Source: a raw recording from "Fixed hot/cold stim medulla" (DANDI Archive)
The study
The authors image live larval zebrafish by two-photon microscopy while the water flowing past them is warmed and cooled, to ask how neurons of the medulla represent hot and cold stimuli.

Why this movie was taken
It is one of many recordings; optical planes were recorded one after another, each during its own run of the same roughly 18 min temperature sequence. This is plane index 16 of fish 88 (6 days post fertilisation, nac -/-; Elavl3-H2B:GCaMP6s), aimed at the medulla (hindbrain); neighbouring regions may be in view. The nuclear calcium indicator makes each small spot a neuronal nucleus, brighter when that neuron is active. One grey panel, 0-1068 s, 171 frames, each a 6.3 s average (15 raw frames), so faster events are blurred. Pixels 0.893 µm (field about 400 µm). Approximate temperatures: 24.6 °C at start; cooling to 18.6 (25-77 s); stepwise warming, with partial coolings, to 34 (77-224 s); near 32.3 (250-319 s); cooling to 18.4 (319-413 s); warming to 25 (497-540 s) and 32.4 (626-660 s); cooling to 25.5 (731-807 s) and 18.4 (868-920 s); warming to 29 (970-1006 s); cooling to 25.3 (1020-1050 s); warming to 30.4 at the end. Light smoothing, fixed contrast, gamma 0.75; no motion or bleaching correction; focus may drift; orientation may be rotated or mirrored.

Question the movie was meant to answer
Does the fluorescence of nuclei in this plane change with water temperature, and if so where, when and in which direction?

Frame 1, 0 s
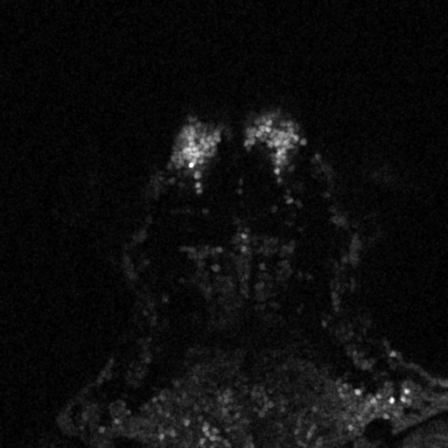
This is the head of a living 6-day larval zebrafish, an animal whose body temperature follows the water, so cooling or warming reaches skin and brain together. In other work on larvae, trigeminal sensory neurons report temperature to the hindbrain, where neurons encode heat level, its rate of change, or cold, and help adjust swimming. The experiment asks whether neurons in this plane raise or lower their activity as water cools to about 18 °C and warms to about 34 °C. Active neurons admit calcium, which reaches the nucleus and brightens H2B:GCaMP6s, slowly and with lingering decay.

At about 24.6 °C, before the first cooling, the tissue is at baseline. Two dense, roughly mirror-paired groups of neurons flank the midline at the narrow end, each trailing a short string of nuclei; one nucleus at the edge of one group is especially bright. In neighbouring planes of this fish the hindbrain tapers out of view at this end, so it is probably caudal. The dense groups would then lie in the posterior hindbrain, where inferior olive neurons form clusters at this age (PMC8391264), a possible but unproven identity. Sparser, dimmer nuclei lie along the midline, thin bands border the flanks, and the broad, probably rostral end holds dim tissue with scattered bright cells, more on one side. Dark spaces are probably fibre-rich or unlabelled tissue. One frame cannot separate activity from indicator expression or packing. Warming itself can also dim the indicator, so later comparisons between cells matter.

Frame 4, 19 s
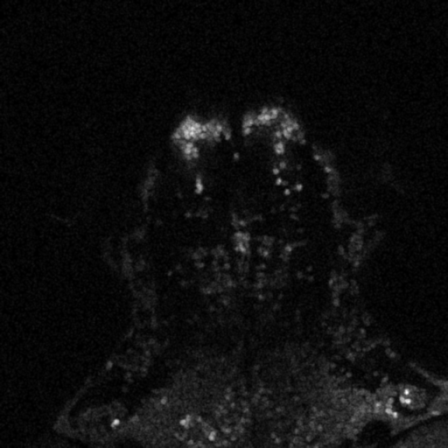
The neurons are still in steady water at about 24.6 °C, so nothing here can be a response to cooling, which starts near 25 s. Different nuclei come into view across the whole field: both dense groups become thinner arcs that trail strings with different nuclei, more midline nuclei become visible, and rounded outlines emerge at the outer corners of the broad end. Neurons do not rearrange in 19 s, so the head has probably shifted slightly in depth relative to the imaging plane, as the larva settles or the focus drifts. The shift is fastest early and slows near the dense groups after 13 s.

The very bright nucleus at the edge of one group is gone by 6 s. It may have left the plane, since H2B:GCaMP6s usually decays slowly, but a fall in its activity cannot be excluded. This weakens 0 s as a cell-by-cell baseline; nuclei that persist just before cooling are a safer reference.

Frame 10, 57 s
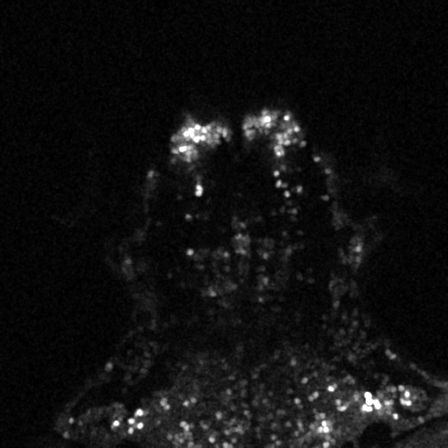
Cooling has begun, and selected neurons are raising their calcium, so their H2B:GCaMP6s brightens. The first are a few near one outer corner of the broad end, by about 31 s. Their counterparts at the opposite corner follow by 38-44 s, alongside many nuclei in both dense groups and beside the midline in the broad end. Part of one string brightens by 50 s, and a nucleus in the other string, plus one at the lateral edge of the midline field, only by 57 s, near 21 °C. Such staggering probably reflects different cold thresholds or inputs, though slow nuclear calcium and averaging blur true onsets.

Cooling can brighten the indicator itself, and the diffuse signal at the broad end does rise by roughly a quarter, which out-of-focus active nuclei could also supply. The midline clusters change little, while the left and right dense groups gain roughly half to two thirds, so a uniform optical effect cannot explain the pattern. Some depth drift continues, as the lone nucleus between the dense groups fades, but many brightening nuclei hold their positions, favouring activity. With the water still cooling, they could be encoding either cold or falling temperature; spontaneous activity also remains possible until later coolings repeat it.

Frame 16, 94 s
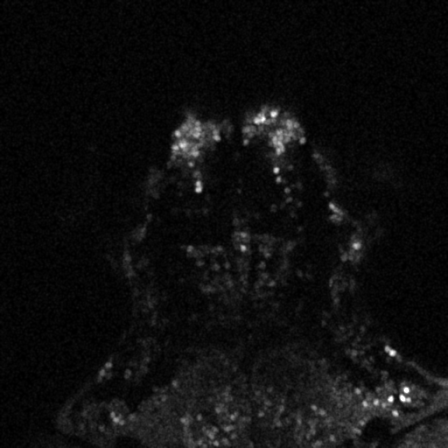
As the water nears its coldest point, about 18.6 °C at 77 s, more neurons join the rise. The nucleus at the lateral edge of the midline field, already bright at 57 s, keeps strengthening, a few beside the midline join from 69 s, and clusters along the flanks build from 57-69 s; all peak around 75-82 s, while the strings stay bright. Late recruitment near the minimum fits neurons driven by cold itself rather than by the steepest cooling, though slow nuclear calcium could also delay the peak.

Once warming starts, H2B:GCaMP6s falls in both dense groups, one string and the broad end, mostly between 82 and 94 s. Loss of cold drive probably contributes, but the plane is also shifting: many nuclei at the broad end give way to smooth, diffuse tissue, and the lateral midline nucleus fades within one frame, fast for this indicator. Several nuclei at one outer corner and along that flank stay bright, so dimming is not uniform. The earlier case for activity over drift was probably too confident; later coolings must test it.

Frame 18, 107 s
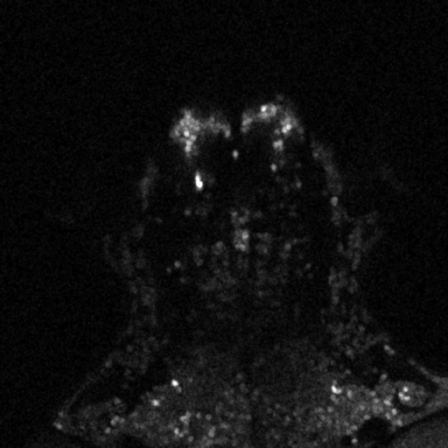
As the water finishes rewarming to about 25 °C, the head is probably moving back through the imaging plane, so most changes cannot yet be read as neurons responding to warmth. Both dense groups thin into arcs again, the lone nucleus between them returns, and a rounded outline reappears at one outer corner, all as near 19 s. The bright nuclei along one flank fade mostly between 94 and 101 s, fast for H2B:GCaMP6s to decay by itself.

The best candidates for real activity are few. The two-nucleus end of one string brightens through 101 and 107 s while its counterpart string dims, and a roughly mirror-placed pair of nuclei brightens in the broad end. These could be warmth-activated neurons, or strongly labelled nuclei entering the plane.

If temperature itself moves the head, perhaps by expanding the mount, drift will recur with every cooling, so repetition alone, which I proposed as the test, would not suffice; the same nuclei must stay identifiable.

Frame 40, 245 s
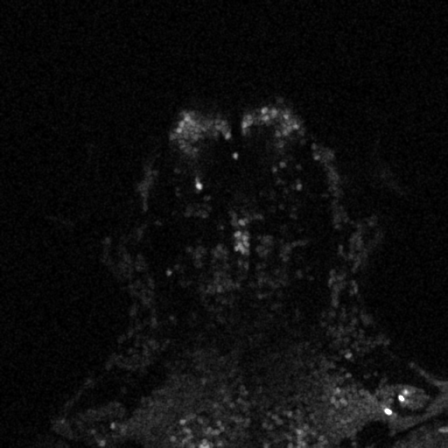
Bursts of warming, rather than heat itself, now recruit neurons. As the water climbs from 24 to 30.7 °C, many nuclei on both sides of the broad end's midline brighten from about 151 s, peak at 163 s and largely fade by 182 s during the partial cooling. On the next step to 34 °C they rise again from 207 s, peak at 220 s and fade by 232-245 s although the water is still above 32 °C. One side of the midline field joins at 163 and 220 s, and nuclei at the medial edges of the dense groups shine at 151-157 and 207 s.

The indicator should dim when hot, so these rises favour activity. The plane shifts during warming too, but it had shifted at least as far around 107 s, at about 25 °C, without this response, so rising temperature probably has to pass about 28 °C.

Most of both dense groups lose about a third of their signal between 107 and 245 s, as expected if their cooling drive has gone, with a brief recovery in one at 144-151 s. The two-nucleus string end and the lone nucleus between the groups wax and wane, which could be activity or tilting in and out of focus.

The mirror-placed pair I proposed as warmth-activated is lost by 132 s, so it does not signal sustained heat, but similarly placed nuclei brighten again at 163-170 s.

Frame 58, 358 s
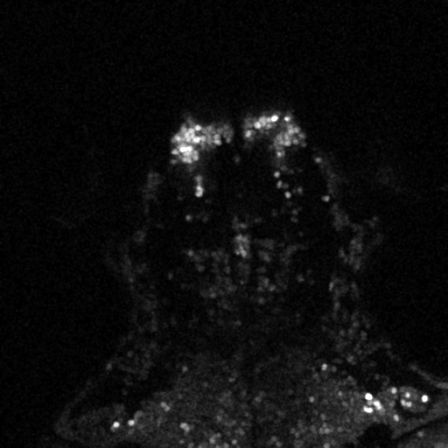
While the water holds near 32.3 °C, most neurons keep a steady, low signal from 245 to 320 s. The lone nucleus between the dense groups and the midline cluster stay in view, so the plane is nearly stable, which suggests drift follows temperature change. Two bright nuclei at one outer corner fade during this hold, perhaps adapting to heat or ending spontaneous activity.

Cooling then recruits the dense groups, modestly by 339 s and strongly by 358 s, along with both strings and nuclei at both outer corners. The same regions brightened in the first cooling. If cooling is steady, the water is still near 26-27 °C, so these neurons probably respond to falling temperature rather than absolute cold. The midline cluster does not brighten, arguing against a uniform optical effect of cooling. However, the lone nucleus fades again and the groups shift, so new nuclei entering the plane probably contribute.

The persistent string end brightens here too, weakening my proposal that it is warmth-activated.

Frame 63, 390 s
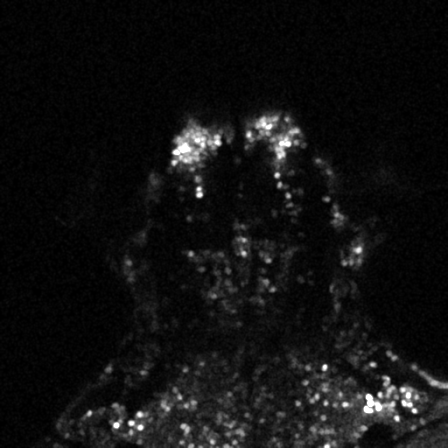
As cooling carries on, more neurons are recruited, in an order that suggests different cold thresholds. The dense groups, already active, strengthen mainly where they border the strings, and one string's root brightens by 371 s. Two nuclei in the midline cluster, and others in the midline field, follow from about 377 s. Nuclei along both flanks, more strongly on one, join only at 383-390 s. If cooling is steady, the water has passed from about 24 to 22 °C by then, below the starting temperature, so these late cells probably encode cold itself, as I inferred for late recruits in the first cooling.

The strings and midline nuclei hold their places as they brighten, favouring activity. At the broad end, many nuclei appear between 371 and 390 s, but smooth tissue gives way to separate cells and a rounded outline at one outer corner breaks up, so drift probably contributes there. The midline cluster's silence, which I used against a uniform optical effect, has ended; the uneven brightening across cells now carries that argument, less decisively.

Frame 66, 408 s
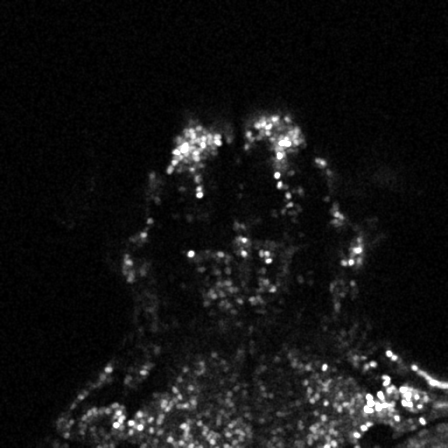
As the water falls from roughly 22 to 19 °C, assuming steady cooling, cold-activated neurons are probably still being driven harder. A nucleus at the lateral edge of the midline field brightens steeply to become one of the strongest there, with no matching partner across the midline. It is probably the cell recruited near the minimum of the first cooling, and it again lights up only as the water reaches about 22 °C, making it the best candidate so far for encoding cold itself. A small group in the opposite half of the field also strengthens, as do nuclei along both flanks, including a chain bordering the broad end. Some flank cells could be sensory ganglion neurons, but their identity is unknown.

The broad end gains too, by about a third beside its midline and more at the outer corners. The dense groups gain little overall, but their brightest nuclei already sit at the top of the displayed range, so this apparent plateau is weak evidence for a cooling-rate signal rather than a level signal. The midline field and flanks barely move as they brighten, favouring activity, while the outer corners reshape as other nuclei appear, so drift still contributes there.

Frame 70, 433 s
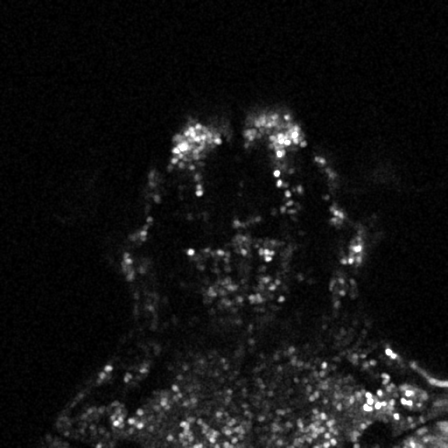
Cooling ends near 413 s and the water then holds at about 18.4 °C, so neurons that signal falling temperature should now lose drive while those signalling cold itself should keep firing. The nucleus at the lateral edge of the midline field stays bright through 433 s, strengthening its case for encoding cold. The three-cell group in the opposite half also persists, as do one string and the larger cluster on one flank. By contrast, the bright pair in the midline cluster holds until 421 s, then fades by 433 s, which suits a rate signal or adaptation to cold.

The dense groups stay largely bright some 20 s into the hold, so my reading of them as mainly cooling-rate cells now looks less secure, although slow nuclear calcium could prolong their signal. Drift still complicates this: one dense group blurs medially while different nuclei sharpen laterally, a faint chain emerges ahead of the midline cluster, and both outer corners reshape as many nuclei dim. The midline pair's fading could therefore be partly loss of focus, though its neighbours hold.

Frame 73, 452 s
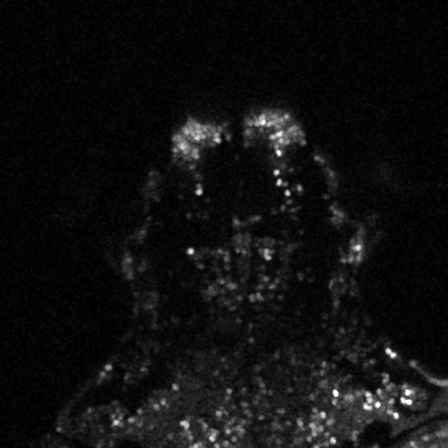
With the water held near 18.4 °C, many cold-recruited neurons are now losing calcium. The brightest nuclei in both dense groups dim progressively from 433 to 452 s, including those bordering the strings, leaving a more even glow. The three-cell group in the midline field and the clusters along both flanks also weaken, so their persistence at 433 s was probably partly lingering nuclear calcium. Decline in constant cold fits neurons that signal cooling rate or adapt, and partly restores my rate reading of the dense groups.

The unpaired nucleus at the lateral edge of the midline field and the two-nucleus end of one string fade much less, as do several nuclei in the other string. These remain the better candidates for sustained cold coding.

Depth drift still contributes, since nuclei sharpen medially in one dense group while bright ones disappear laterally. One broad-end nucleus is strikingly bright only at 452 s, so spontaneous activity or entry into the plane is as likely as a temperature response.

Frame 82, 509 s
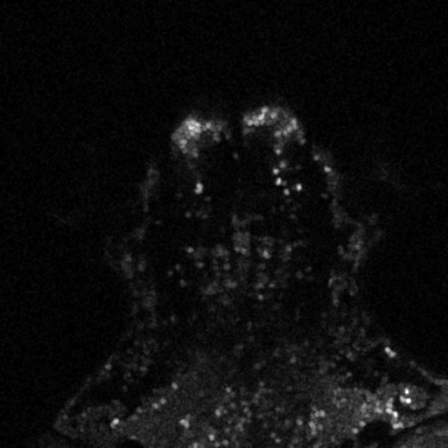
Most cold-recruited neurons keep losing calcium while the water is still near 18.4 °C, which fits adaptation or a cooling-rate signal. The nucleus at the lateral edge of the midline field falls to about half its peak by 465 s and a third by 471 s, but then levels off, still several-fold above its level before cooling, through 503 s. It is therefore mainly adapting, with a smaller sustained signal, so calling it the best sustained-cold candidate was too strong. The larger flank cluster holds until about 471 s, then fades by 490 s, still before warming begins near 497 s; its decline therefore cannot be a response to warmth.

Nuclei in one string and the two-nucleus end of the other persist through the hold and the first seconds of warming. They are the better remaining candidates for sustained cold, although the string end was also bright in warm water, so it is not cold-specific. The outermost nucleus of the first string strengthens by 471 s, also in constant cold.

A group beside one outer corner flares briefly at 477-484 s without any temperature change, and the lone nucleus between the dense groups returns around 477-490 s as the plane settles back. Some broad-end losses are probably depth shifts. At 509 s no clear warmth-driven activation is visible.

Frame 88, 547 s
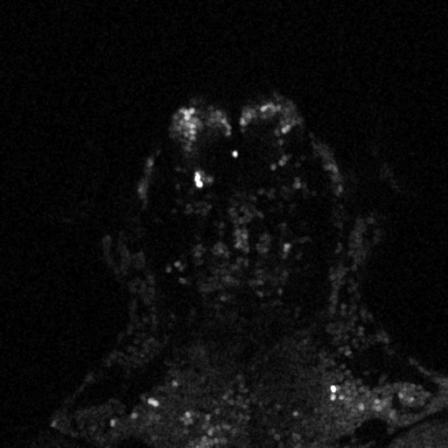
As the water warms from about 18.4 to 25 °C, neurons in one string lose calcium. They had stayed bright through the cold hold, then dim from 521 s, with the outermost nucleus fading last, by about 534 s. The timing fits loss of sustained cold drive, and the same string dimmed in the first rewarming, so it is now the better candidate for encoding cold. The last of the lateral midline-field nucleus's signal also goes, by 521 s.

The two-nucleus end of the opposite string does the reverse, brightening sharply from 528 s and staying bright just after warming ends. It also rose in the first rewarming, which argues against my listing it as a sustained-cold candidate and revives a response to rising temperature. However, the lone nucleus between the dense groups brightens alongside it, and the groups show different nuclei along their medial edges, so the shift of the plane that accompanies warming could explain much of both changes.

At the broad end, nuclei in one outer corner fade while a roughly mirror-placed pair nearer the midline lights up at 521-540 s, where the pair appeared in the first rewarming. That repetition suggests a transient response to rising temperature, but the plane shifts the same way each time. The wider zone beside the midline, which brightened in hotter steps, stays quiet.

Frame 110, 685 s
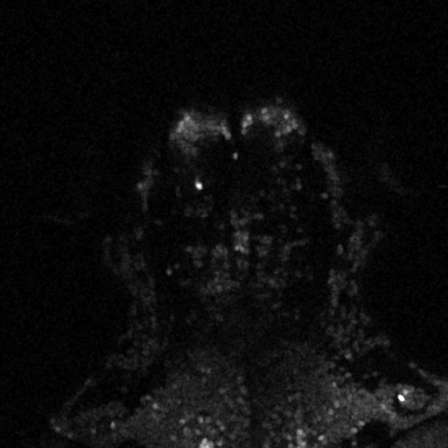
The neurons are not silent in the 25 °C hold. Both dense groups brighten by roughly half between about 559 and 628 s, and a nucleus on one side of the midline field stays bright until about 616 s. The temperature is constant, so recovery after warming or spontaneous activity could be responsible; the plane settling back contributes early, but the groups keep gaining after it has settled by about 591 s.

Warming from 626 s then recruits many nuclei on both sides of the broad end's midline. They rise by 641 s, peak at 647-653 s, with the water near 30-31 °C, and are already weakening at 660 s as warming ends. One side of the midline field and nuclei at the medial edges of the dense groups join at 647-653 s, and mirror-placed broad-end nuclei light up again. The same places responded in the earlier hot steps. Their early peak suits a signal of rising temperature above about 28 °C rather than of heat itself, and the rise begins before the plane moves. One nucleus within an outer corner stays bright at 685 s.

Most of both dense groups dims to a diffuse glow by 660 s. Lost drive, heat suppression or thermal dimming of the indicator could contribute, although the broad end's rise argues against dimming alone.

The two-nucleus string end stays bright through the 25 °C hold, even as the lone nucleus between the dense groups dims, then fades late in warming. That weakens my rising-temperature interpretation; its partial return, as one nucleus, suggests drift.

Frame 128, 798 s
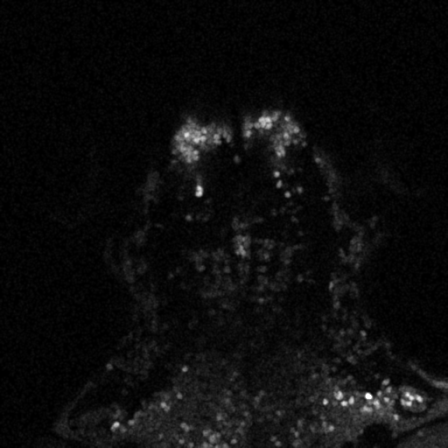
Cooling from about 32.4 °C, which begins near 731 s, again recruits neurons while the water is still warm. The dense groups change little through the hot hold, begin to brighten by 766 s, when steady cooling would put the water near 29 °C, and gain further by 798 s, near 26 °C. Many nuclei beside one outer corner join strongly by 798 s, with fewer at the opposite corner. The string that dimmed on warming to 25 °C lights up several nuclei, the outermost already by 760 s. It is active at temperatures near those at which it fell silent, so it probably responds to falling temperature as well; calling it a cold encoder was too narrow.

The midline cluster does not brighten, against a uniform optical effect, but the lone nucleus between the groups fades, so drift contributes. The bright nucleus in an outer corner fluctuates but remains active through the hot hold and dims only around 735 s, just as cooling begins; a neighbour follows by 754 s. They may therefore report sustained heat rather than adapt to it, although their fluctuation leaves spontaneous activity possible. The opposite string end stays visible through heat and cooling, so it separates neither.

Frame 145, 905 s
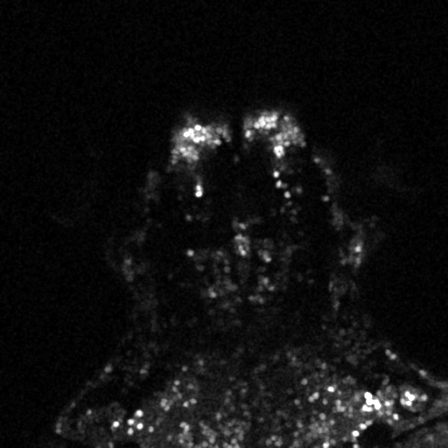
The split cooling helps separate the neurons' responses to falling temperature from those to cold itself. During the hold near 25.5 °C, the dense groups and outer-corner cells lose some calcium by 854 s, consistent with fading cooling drive. The midline cluster brightens briefly from 804 s, in the last seconds of cooling, peaks at 810 s and is gone by 836 s; it could be a cooling response or spontaneous. When cooling resumes at 868 s, the dense groups, outer corners and one string strengthen by 886 s. Between 886 and 905 s, with the water probably near 20-22 °C, the lateral midline-field nucleus, nuclei in the opposite half and both flank clusters join.

This order repeats the first two coolings, in which the lateral nucleus also appeared near 21-22 °C. The late cells stayed quiet while the water fell from 32.4 to 25.5 °C. The present cooling is faster than that step, but the second cooling was faster still and also left them silent until about 22 °C, so rate alone cannot explain their recruitment. They probably need cold itself, although the lateral nucleus's earlier decline at 18.4 °C shows that its response is partly transient. The lone nucleus fades again and smooth broad-end tissue becomes cellular, so drift contributes there.

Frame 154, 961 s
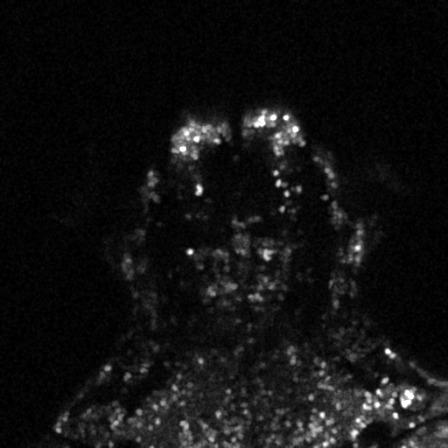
Cooling ends near 920 s, and neurons that follow falling temperature lose drive while the water holds at about 18.4 °C. The dense groups peak around 917-924 s, then dim, most clearly at one string's root by 955 s. The midline pair also fades by 942 s, about 20 s into the hold, as in the previous cold hold. That repeated timing supports a signal of cooling rate, or adaptation to cold.

The lateral midline-field nucleus brightens as cooling ends and stays bright at 961 s. This shows a response outlasting cooling, but it previously faded only about 50 s into the hold, so sustained cold coding remains unproven. Nuclei in both strings and the larger flank cluster also persist.

Chains along both flanks sharpen around 955-961 s in constant cold, as the faint chain ahead of the midline cluster returns and dense-group nuclei change. A recurring depth shift is therefore likelier than late cold recruitment, and probably contributes to the dimming at the outer corners.

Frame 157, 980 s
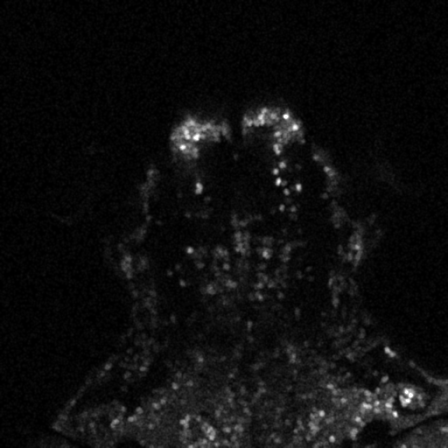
Rewarming begins near 970 s, and cold-recruited neurons are losing calcium. The lateral midline-field nucleus is already weakening by 967 s, before the water warms, whereas the three-cell group opposite and the larger flank cluster hold until then; all fall through 974 and 980 s. The lateral nucleus began to fall at a similar delay, about 40-50 s, in the previous cold hold with no warming, so adaptation probably starts its decline here too. Loss of cold drive may then add to it.

Some other neurons also weaken before warming: bright medial nuclei in one dense group and the two-nucleus string end are already dimmer at 967 s. Most of the opposite string stays visible, as it did early in the previous warming, so its cold drive may outlast these cells'.

At the broad end, separate nuclei give way to smoother tissue and a rounded outline sharpens in one outer corner, while faint nuclei appear beside the midline field. Depth drift therefore probably exaggerates the losses, and no clear warmth-activated group stands out yet.

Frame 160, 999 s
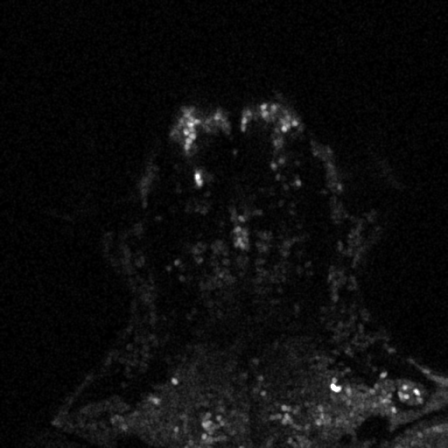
As the water warms steeply toward 29 °C, cold-recruited neurons lose calcium while a few others gain it. The lateral midline-field nucleus all but disappears into its dim surroundings by 986 s. The string opposite the two-nucleus end stays bright at 986 s, then fades through 999 s, its outermost nucleus longest. That repeats the 497-540 s warming, with a similar delay of just over 20 s, so the delay may reflect slow nuclear calcium decay more than a temperature threshold.

The two-nucleus string end brightens steadily and the midline cluster sharpens and strengthens. In the broad end, roughly mirror-placed nuclei brighten from 986 s, far more strongly on one side. They are probably the pair seen in the earlier rewarmings; if so, ruling out sustained heat coding still leaves a transient response to rising temperature. The wider zone beside the midline gains little, and the water is still below about 28 °C.

The whole head shifts farther than in any earlier warming, by about 4 µm within the plane. The lone nucleus between the dense groups is still barely visible, but the groups become arcs and many broad-end nuclei vanish, so the shift could explain part of both gains and losses.

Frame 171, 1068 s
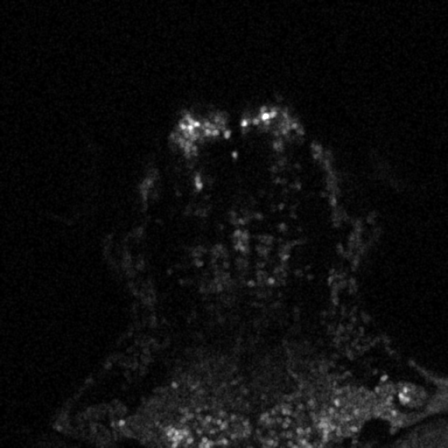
Selected neurons follow the last small temperature swing. As the water reaches 29 °C, the dense groups and the string opposite the two-nucleus end dim, bottoming out around 1024 s. Cooling to 25.3 °C then brings several of that string's nuclei back by 1043-1055 s and raises both dense groups by roughly two thirds; rewarming dims the string by 1068 s. The water never becomes cold here and the plane has nearly settled by 1043 s, which strengthens the case for a falling-temperature signal. However, the two-nucleus end rises and falls at the same times, and the lone nucleus peaks at 1024 s, so depth drift may contribute.

In the last frame of the final warming, as the water passes about 28 °C, many broad-end nuclei beside the midline brighten together. They did so in the three earlier warmings to 30 °C or more and responded little to the warming that stopped at 29 °C. The plane barely moves this time, making this zone the best candidate for encoding rising temperature in warm water. Medial nuclei in both dense groups brighten too, as in those warmings, so treating those groups as cooling-driven alone was too simple; they probably mix cell types. The mirror-placed pair's stronger member largely fades by 1011 s, fast for H2B:GCaMP6s, suggesting drift.

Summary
A larval zebrafish takes the temperature of its water. In other work, sensory neurons relay temperature to hindbrain cells encoding level or rate of change. Here, H2B:GCaMP6s reports slow nuclear calcium. During cooling (25-77, 319-413, 731-807 and 868-920 s), neurons in two dense paired groups, one string and the outer corners brightened. They responded while water was still warm (358 and 798 s), suggesting a falling-temperature signal. In the three coolings to about 18.5 °C, a lateral midline-field nucleus, cells opposite and flank clusters joined only near 20-22 °C (57-82, 383-408 and 886-905 s). In the second hold at 18.4 °C many cells dimmed before rewarming (433-490 s), suggesting rate coding or adaptation. Broad-end neurons beside the midline, one side of the midline field and medial dense-group nuclei brightened in brief bursts as water warmed past about 28 °C (163, 207-220 and 641-653 s); the broad-end and medial dense-group nuclei did so again at 1068 s. Most of the dense groups dimmed on warming. The head shifted one way during cooling and the other during warming, returning in holds, so some changes reflect different nuclei entering the plane.

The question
Yes in selected places, though not cell by cell. Cooling brightens the dense groups, one string and outer corners (358, 798 and 886 s), and deeper cold adds the lateral midline-field nucleus and flank clusters (75-82, 408 and 905 s). Warming dims the string (521-534, 986-999 s) and most of the dense groups, and transiently brightens broad-end nuclei beside the midline (163, 220, 650 and 1068 s). The same broad-end zone also brightens in deep cold, in a largely different pattern of nuclei. Repetition and unequal responses among neighbours favour real activity over a uniform optical effect. The warm bursts are not drift alone: similar or larger shifts near 107 and 540 s, at about 25 °C, brought none. However, the shift follows the rate of temperature change, which confounds any falling- or rising-temperature signal. The narrow end is probably caudal, so the dense groups are probably posterior hindbrain, but cell-by-cell tuning and exact identities remain unresolved.

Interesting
The late cells stayed quiet from 32.4 to 25.5 °C but joined near 20-22 °C in three coolings. Rate alone cannot explain this, because the fastest cooling also left them silent until about 22 °C. In the second cold hold the lateral nucleus fell to half about 50 s in, then kept a smaller signal until rewarming. It may combine a cold threshold with partial adaptation; confidence is moderate. Equal-rate cooling to several endpoints, each held for minutes, would separate threshold, rate and adaptation.

The warm-burst neurons peaked before or as warming ended and faded while the water stayed hot, and they ignored warming from 18 to 25 °C. They may signal rising temperature only above about 28 °C; confidence is moderate. Warming ramps of equal rate from different starting temperatures would test this.

The two strings often behaved oppositely on rewarming: one dimmed while the opposite two-nucleus end brightened (528-547 and 986-999 s). They could be oppositely tuned, but that end also stayed bright across heat and cold. Confidence is low. Repeating the sequence with a temperature-insensitive red nuclear marker and volumetric drift correction would separate tuning from movement.

